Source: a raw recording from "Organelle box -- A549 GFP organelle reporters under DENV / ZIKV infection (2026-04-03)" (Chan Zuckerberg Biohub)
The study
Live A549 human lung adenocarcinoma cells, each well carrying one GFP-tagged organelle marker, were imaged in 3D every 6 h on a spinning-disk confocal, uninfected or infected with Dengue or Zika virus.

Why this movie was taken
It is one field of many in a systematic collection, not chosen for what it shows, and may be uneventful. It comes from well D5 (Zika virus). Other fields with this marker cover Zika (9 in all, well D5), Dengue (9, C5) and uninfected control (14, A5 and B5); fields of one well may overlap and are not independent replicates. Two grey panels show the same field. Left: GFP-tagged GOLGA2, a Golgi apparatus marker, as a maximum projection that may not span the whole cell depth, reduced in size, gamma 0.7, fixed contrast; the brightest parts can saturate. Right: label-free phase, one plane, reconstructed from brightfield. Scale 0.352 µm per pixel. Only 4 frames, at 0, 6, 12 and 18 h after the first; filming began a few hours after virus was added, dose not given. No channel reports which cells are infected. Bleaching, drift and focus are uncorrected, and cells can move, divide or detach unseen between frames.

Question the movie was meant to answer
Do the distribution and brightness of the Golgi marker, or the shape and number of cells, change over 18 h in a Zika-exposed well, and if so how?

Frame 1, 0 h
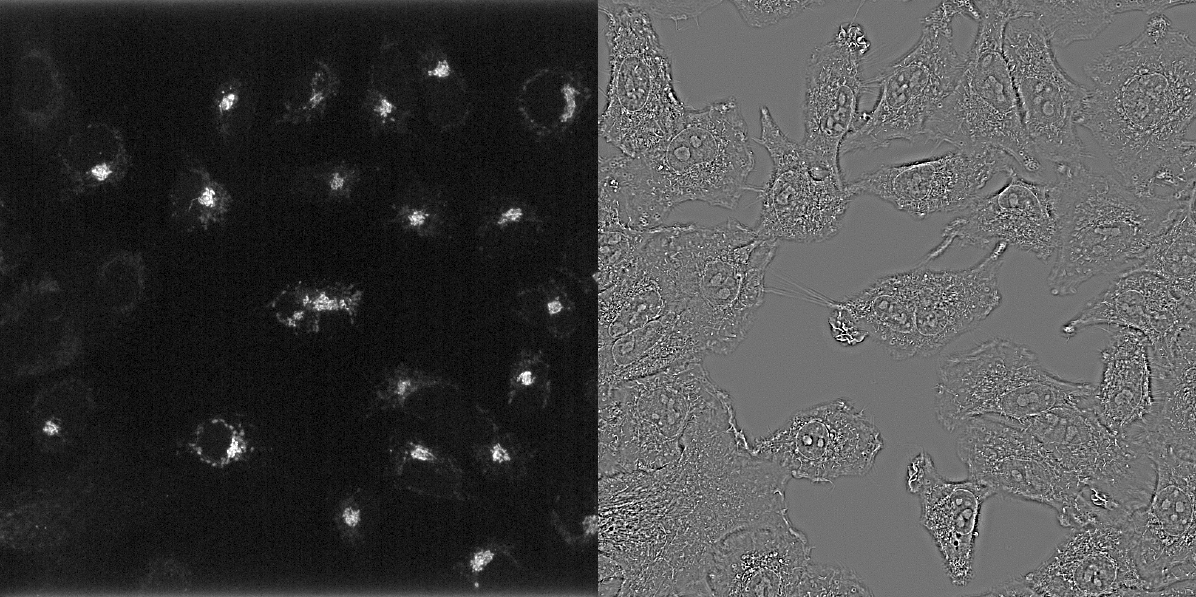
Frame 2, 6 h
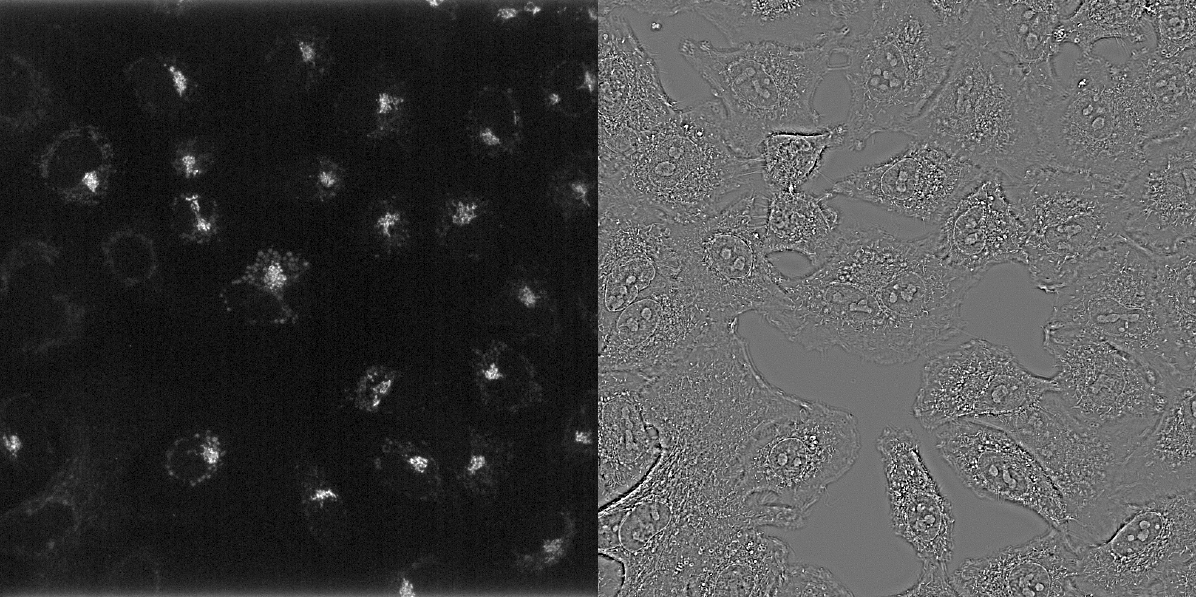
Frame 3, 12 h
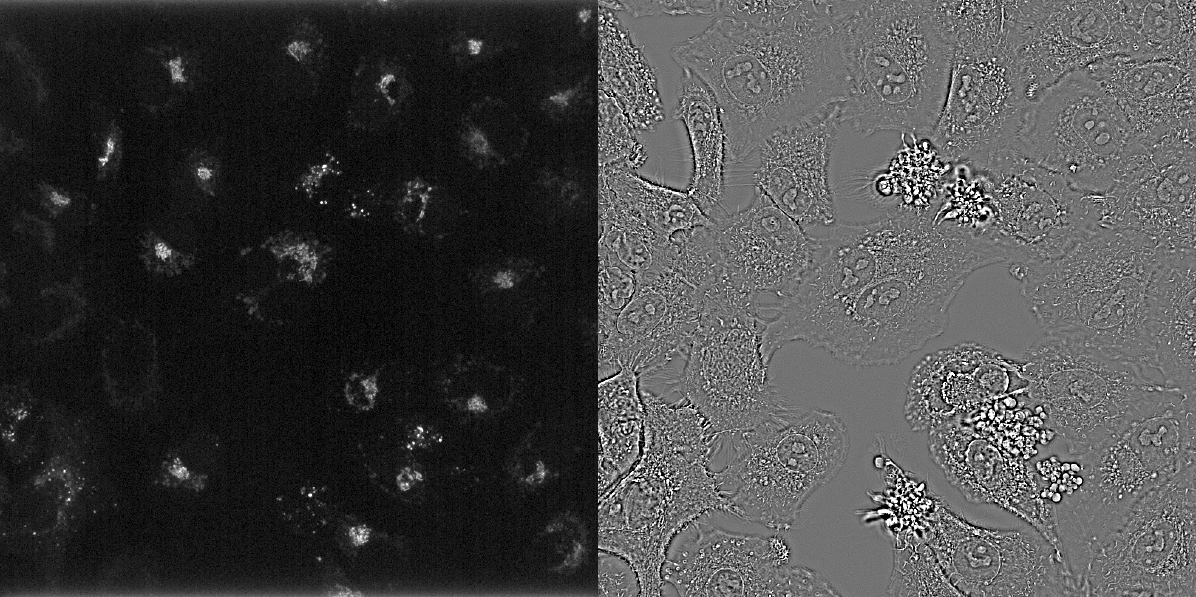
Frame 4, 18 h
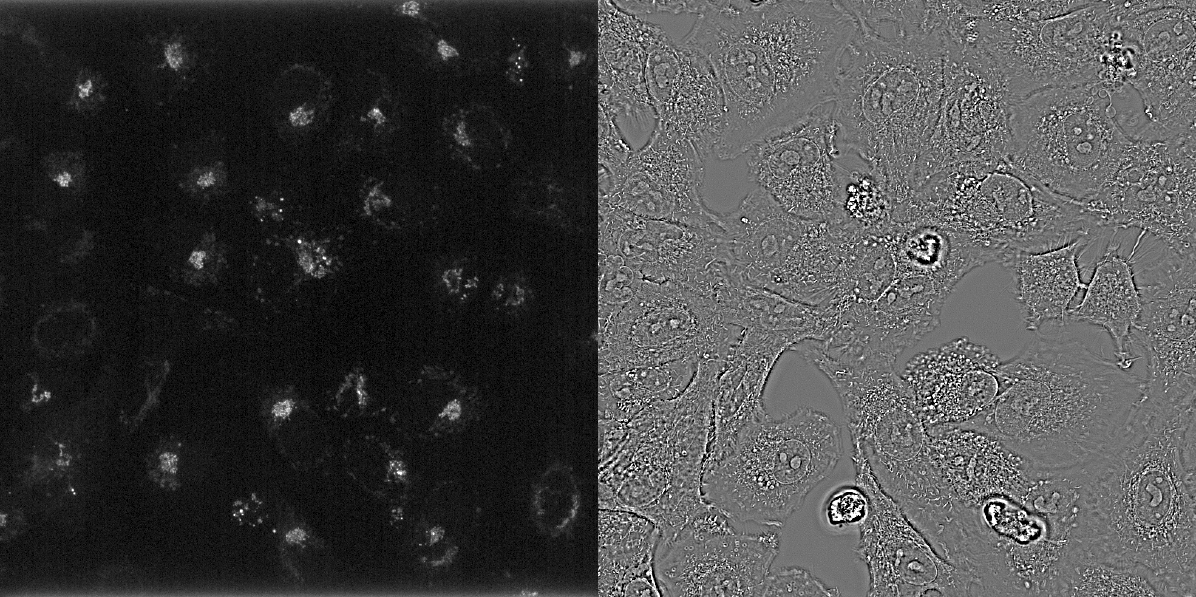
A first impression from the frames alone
Dying cells seem to have had ordinary compact Golgis 6 h earlier. Near the sites of the upper clusters and of the lower-gap cluster, the 6 h frame shows attached cells with compact juxtanuclear GOLGA2; at 12 h those places hold blebs and scattered bright puncta. Cells with already opened Golgis nearby survive instead. If the matches are right, Golgi opening is not a necessary early stage of this death, and ribbon breakup occurs within the last 6 h, consistent with late caspase cleavage of golgins. Matching cells across 6 h by position is inference.

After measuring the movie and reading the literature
Dying cells had ordinary Golgis hours before
In most cases we could match, cells that had broken into blebs had shown a normal, compact Golgi six hours earlier, but so do most cells, so this neither predicts death nor says whether the Golgi or the cell surface breaks up first.

What cannot be tested comes first: with frames 6 h apart, no caspase reporter and no infection marker, this movie cannot give the order of Golgi break-up and blebbing, its mechanism, or any link to Zika. A test of whether compact Golgis predict death could be run, and it came out negative.

The observation itself is mostly sound. Attached cells near the sites of the 12 h clusters had, at 6 h, one compact Golgi beside the nucleus (radius of gyration 7.6-8.9 px for the four adopted matches, frame median 10.1; 98-100% of thresholded area in one piece). The four clusters held separate bright puncta, with 26-74% in the largest piece, overlying the blebbed bodies. For the upper pair identity does not matter: three compact cells became two clusters and one attached cell. The spindle cell is a probable match and the third lower cluster an uncertain one. All four other infected fields give at least one similar case. The best is an isolated cell in the Dengue field: compact at 6 h, slightly hollow at 12 h, blebbed with 14 pieces at 18 h. The only uninfected field opened gave one event, whose matched Golgi was already open.

Does Golgi shape matter? Hand-picked precursors leaned compact (ten cells, p=0.022). Detecting blebbed regions from phase alone removed the lean: 19 of 22 matched regions had unopened Golgis against 78% of all Golgis, mean percentile 0.47, p=0.31, with 11 regions unmatched and some frame shifts poorly estimated. Three matches were open beforehand. Two open-Golgi cells in the main movie survived to 18 h, but that is what the base rate allows. Scattering is also not unique to death: 22 of 51 Golgis in blebbed regions were scattered, but so were 40 of 549 elsewhere.

So the narrow claim stands: an opened Golgi 6 h before blebbing is not required. The wider one, that opening is not a necessary early stage, does not follow, since opening could come minutes to hours before blebbing, as reported in neuroblastoma cells. Golgin cleavage by caspases is established elsewhere but untested here, and blebbing might scatter the pieces. A projection of limited depth could alter piece counts in rounded cells, though compact neighbours in the same frames argue against a pure artefact.

Wild-type A549 cells have been reported to resist Zika-induced death at low dose, a further reason not to credit the virus. No paper comes with the data. This is ordinary apoptosis-like Golgi break-up in one more setting.

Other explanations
1. Base rate: compact precursors simply reflect that most Golgis are compact. For: 19/22 against 78% expected, mean percentile 0.47, p=0.31. About 85% as the reason precursors look compact; it does not dispute the transition.
2. Mismatched cells or drifting debris. For: 6 h gaps, 11 unmatched regions, uncertain C and cluster 3. Against: upper trio and isolated DENV_6 cell. About 10% for the upper pair, 25-30% for the spindle cell, 40% for cluster 3.
3. Golgi opening is an early step lasting under 6 h. For: PMC6636507, slightly hollow DENV_6 Golgi. Against: nothing here can exclude it. About 50%, undecidable.
4. Scattering by blebbing itself rather than golgin cleavage. For: puncta lie in blebs. No test possible. About 25%.
5. Projection or focus artefact. A projection that misses depth could hide pieces of a rounded-up cell or flatten stacked pieces, and blebs may lie partly outside it; saturation is small (52-217 pixels at or above 250 per frame). Neighbours in the same frame stay compact. About 5% for the whole effect; it could change piece counts and brightness.

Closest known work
Nearest opened: PMC6636507, N2a cells after oxygen-glucose deprivation; Golgi fragmentation precedes chromatin condensation and is argued to be causal; it cites Mukherjee 2007 on an early apoptotic event (not opened). Its treatment times of 2-4 h fit inside our 6 h gap, so no conflict. Differs: cell, insult, marker, no virus.
PMC4635215 (opened): review; golgins are cleaved irreversibly in apoptosis and the Golgi is completely disassembled. Same end state.
PMC6992570 (opened): HSV-1 in Bend.3 cells; GM130 loss, Golgi fragmentation and apoptosis at 12-48 h, GM130 partly restored by a caspase inhibitor; fixed populations.
PMC8648732 (opened): Dengue and Zika expand GM130 in BHK-21, Vero E6 and mosquito cells; no follow-up of single dying cells.
PMC7349056 (opened): wild-type A549 cells resisted Zika-induced death at low dose.
PMC10329692 (opened, no Golgi text).
Left as new: only that a few A549 cells in flavivirus-exposed wells go from a compact GFP-GOLGA2 Golgi to scattered puncta within 6 h.

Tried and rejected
Compactness as a predictor of death: hand-picked ten gave p=0.022, rejected because the automatic test gave p=0.31 (0.18-0.39 over settings). A check's precursor matches used a reversed shift sign and are superseded by; its piece-fraction counts do not use the shift. Scattered puncta as a death-only sign: rejected, 40 of 549 unblebbed Golgis also scattered. Drift or focus as the cause: rejected, neighbours remain compact. Tests that could not be run: caspase activity, infection per cell, order within 6 h, more controls. Literature searches did not return the original golgin-cleavage time-lapse papers.

